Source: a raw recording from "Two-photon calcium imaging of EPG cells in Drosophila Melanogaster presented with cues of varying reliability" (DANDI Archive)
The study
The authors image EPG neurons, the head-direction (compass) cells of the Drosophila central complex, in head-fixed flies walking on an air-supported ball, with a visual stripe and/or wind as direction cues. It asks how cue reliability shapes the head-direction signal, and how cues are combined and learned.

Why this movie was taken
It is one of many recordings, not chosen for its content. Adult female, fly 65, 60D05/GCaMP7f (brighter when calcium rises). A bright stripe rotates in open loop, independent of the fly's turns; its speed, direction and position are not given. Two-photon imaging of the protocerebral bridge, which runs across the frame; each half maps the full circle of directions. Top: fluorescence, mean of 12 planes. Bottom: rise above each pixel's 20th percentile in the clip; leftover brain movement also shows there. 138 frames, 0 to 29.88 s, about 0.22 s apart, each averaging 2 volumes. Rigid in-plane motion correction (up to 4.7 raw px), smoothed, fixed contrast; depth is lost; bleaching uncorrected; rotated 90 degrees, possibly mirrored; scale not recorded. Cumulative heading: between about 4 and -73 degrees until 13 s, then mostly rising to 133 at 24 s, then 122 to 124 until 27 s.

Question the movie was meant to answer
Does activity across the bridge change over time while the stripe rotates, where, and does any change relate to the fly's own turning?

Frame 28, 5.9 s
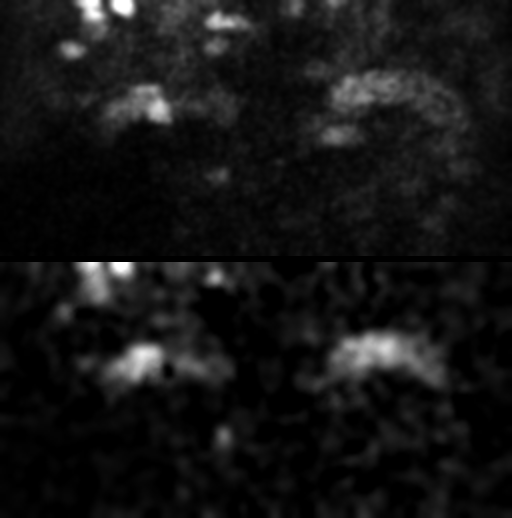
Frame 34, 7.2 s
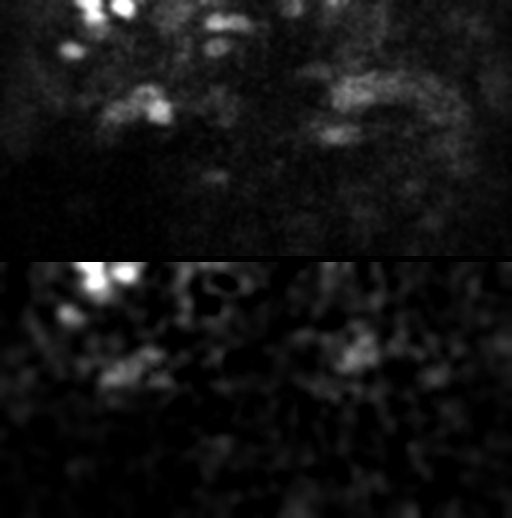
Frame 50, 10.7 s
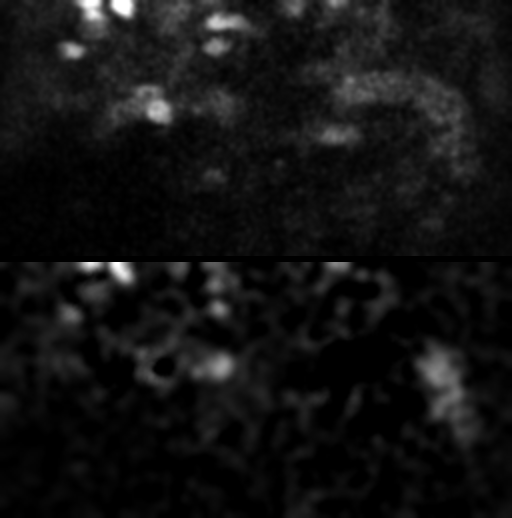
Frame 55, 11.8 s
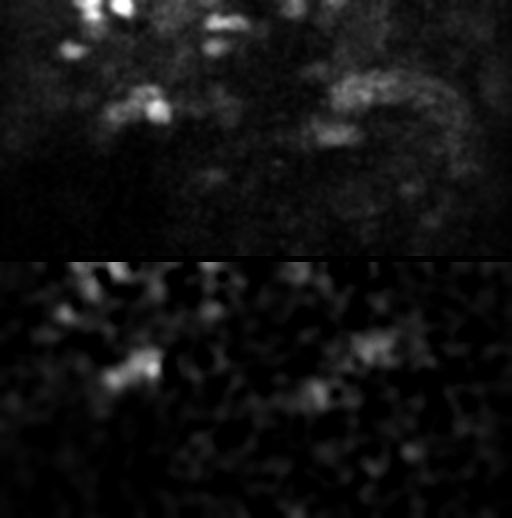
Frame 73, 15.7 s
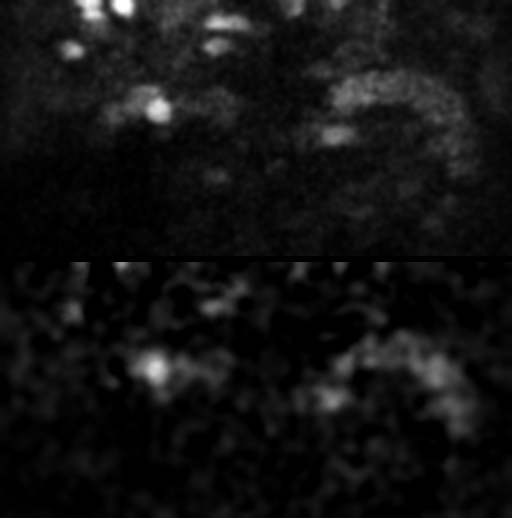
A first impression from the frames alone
One beat of about 1.9 s may run through almost the whole movie, with early laps skipped. Seen: the medial patch leads or lights up near 3.7-4.1, 7.6-7.9, 11.3-11.8, 13.5, 15.3, 17.0-17.4, 21.2, 23.1, 24.9 and 28.8-29.0 s. Inference: these times fall close to one grid of about 1.9 s. Visits come roughly every second beat until about 11.5 s and on most beats later, and the stay from 17.4 to 19.2 s lasts about one beat. My notes split the movie into an early turning-led part and a later rhythm. This grid suggests instead that the periodic drive was present from the start and the bump completed only some of its cycles. The heading lows near 2 and 6 s are also about two beats apart, so the early link to turning could itself be timed by the stripe. The windows are loose and were chosen by eye, so chance alignment is possible.

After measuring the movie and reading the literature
Fast stripe may leave a faint compass beat
In this fly the compass signal carries a weak rhythm of about 1.9 seconds, seen only after the first 11 seconds, and two other flies shown a rotating stripe carry the same period, so it is probably the stripe's rotation time, which the files do not record.

Two deciding tests could not be run: neither the stripe position nor full-rate heading is in the files. One test came out against the finding: before 11.5 s no beat is detectable (joint p = 0.57).

The fly's compass is a bump of activity that should move round the bridge as direction changes. Here a bright stripe circles the fly regardless of what it does. The first reader proposed that visits of the bump to a medial patch fall on a 1.9 s beat from the start, with early laps skipped.

The visits are real, but the grid is looser than it looked. The hand-noted times fit 1.92 s with R 0.98; script-picked peaks reach 0.36-0.75, with some off the grid. Testing the whole bridge needs no hand-picked times. A blind search for a period plus its half returns 1.94 s (p = 0.0007), in both halves but not in cell bodies or background. The half period carries most of this. The 1.92 s part alone is weak (p = 0.046), and absent from the patch after 11.5 s (p = 0.69). Slower changes dominate: only 2 of 17 regions peak near 1.9 s.

The best support comes from other flies. Of 5 open-loop movies, 3 (from 3 flies) carry a period of 1.89-1.94 s: this one, fly 68, which hardly turned and whose bump goes round every 1.921 s, and fly 62 in rec_15982041, which mostly rocks back and forth. The same fly's other movie and a closed-loop movie do not; a second fly 62 movie is unclear. A shared clock, the stripe, is the simplest cause, but inferred: 50 pixel steps per second on a 96-pixel panorama would give 1.92 s, against 1.8 or 2.0 s for the listed speeds.

Could processing have made it? Averaging 12 planes and pairs of volumes cannot easily create a rhythm confined to the bridge, but it blurs depth, and axial movement was not measured. The motion estimate peaks near 1.9 s in the two supporting movies; it also responds to the bump itself, so this is unresolved there. A 30 s clip limits the period to within several hundredths of a second.

The early visits, about 3.9 s apart, are compatible with skipped laps, turning or chance; late timing predicts them poorly (r 0.07). Heading lows at 2, 6 and 9 s do not support turning timed by the stripe.

The nearest paper opened is the source, PMC12321575, whose Extended Data Fig. 7 plots this stimulus. What remains is partial following of a fast stripe, described beat by beat.

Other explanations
1. Chance or eye-chosen windows. For: script-picked peaks fit far less well; early section null; the fundamental is weak; several tests were tried. Against: the blind period search (1.94 s, p = 0.0007) uses no windows. About 15% for the late part; fully viable for the early visits.

2. Early visits follow the fly's own turning. For: by eye, bump position and heading swing together from about 2 to 9 s. Against: at one reading per second no gain beats shuffled headings. Open, about 35% for the early section.

3. Brain motion, light leak or processing. For: a small 1.8 s peak in estimated y motion here, and strong 1.9 s peaks in the motion estimate of the two movies that carry the beat. That estimate also responds to the bump moving, and somata were not tested in those two movies, so stripe-locked movement there is not excluded. Against: no beat in this movie's somata or background. About 8%.

4. Intrinsic rhythm. For: nothing specific. Against: the same period in two other flies and not in the same fly's other movie. About 5%.

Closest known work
- PMC12321575 (opened, passages) is the nearest: same dataset, cells and stimulus; open-loop rotating-stripe responses are in Extended Data Fig. 7, which I could not view. Left as possibly new: only the beat-by-beat description of partial following, which that figure may already contain.
- PMC5440168, Angular velocity integration in a fly heading circuit (opened; a search for 'open loop' found no match): compass and turn-sensitive neurons in walking flies; no open-loop passage found.
- PMC12724720, Octopamine instructs head direction plasticity (opened, passages): closed-loop and dark sessions in the passage seen; no open-loop rotation found.
- PMC10060160, drift and reorientation of head-direction cells (not opened; abstract opening): anchoring and drift when cues rotate, a different assay.
- PMC4699100, tracking in continuous attractor networks (not opened; abstract opening): theory of a bump following a moving input.
- PMC4704792 could not be opened; I recall it as the founding fly compass paper, a lead only.

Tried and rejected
- Whole-record rotary spectrum of the bump: no 1.9 s peak with amplitude weighting (strongest fast peak 2.6 s); the unit-vector version gives 1.81 s. Bump position is noisy here (left-right locking 0.75 against 0.96 in fly 68).
- Patch and other regions alone at 1.75-2.05 s: p 0.03-0.67 by region and noise model.
- Random-event null for the reader's ten times: p near 0, invalid because they were chosen with a beat in mind.
- Stripe light leak as a direct clock: no 1.92 s signal in this movie's background.
- Early bump against heading at 1 s: uninformative; the free gain over-fits.
- 'Early laps skipped': 3 clear visits in 11.5 s are too few for a period test. In fly 62 the 1.92 s component alone is also missed in that window (p = 0.33; joint p = 0.005).
- Not run: somata control in the other movies; stripe phase and full-rate heading (not in the files).

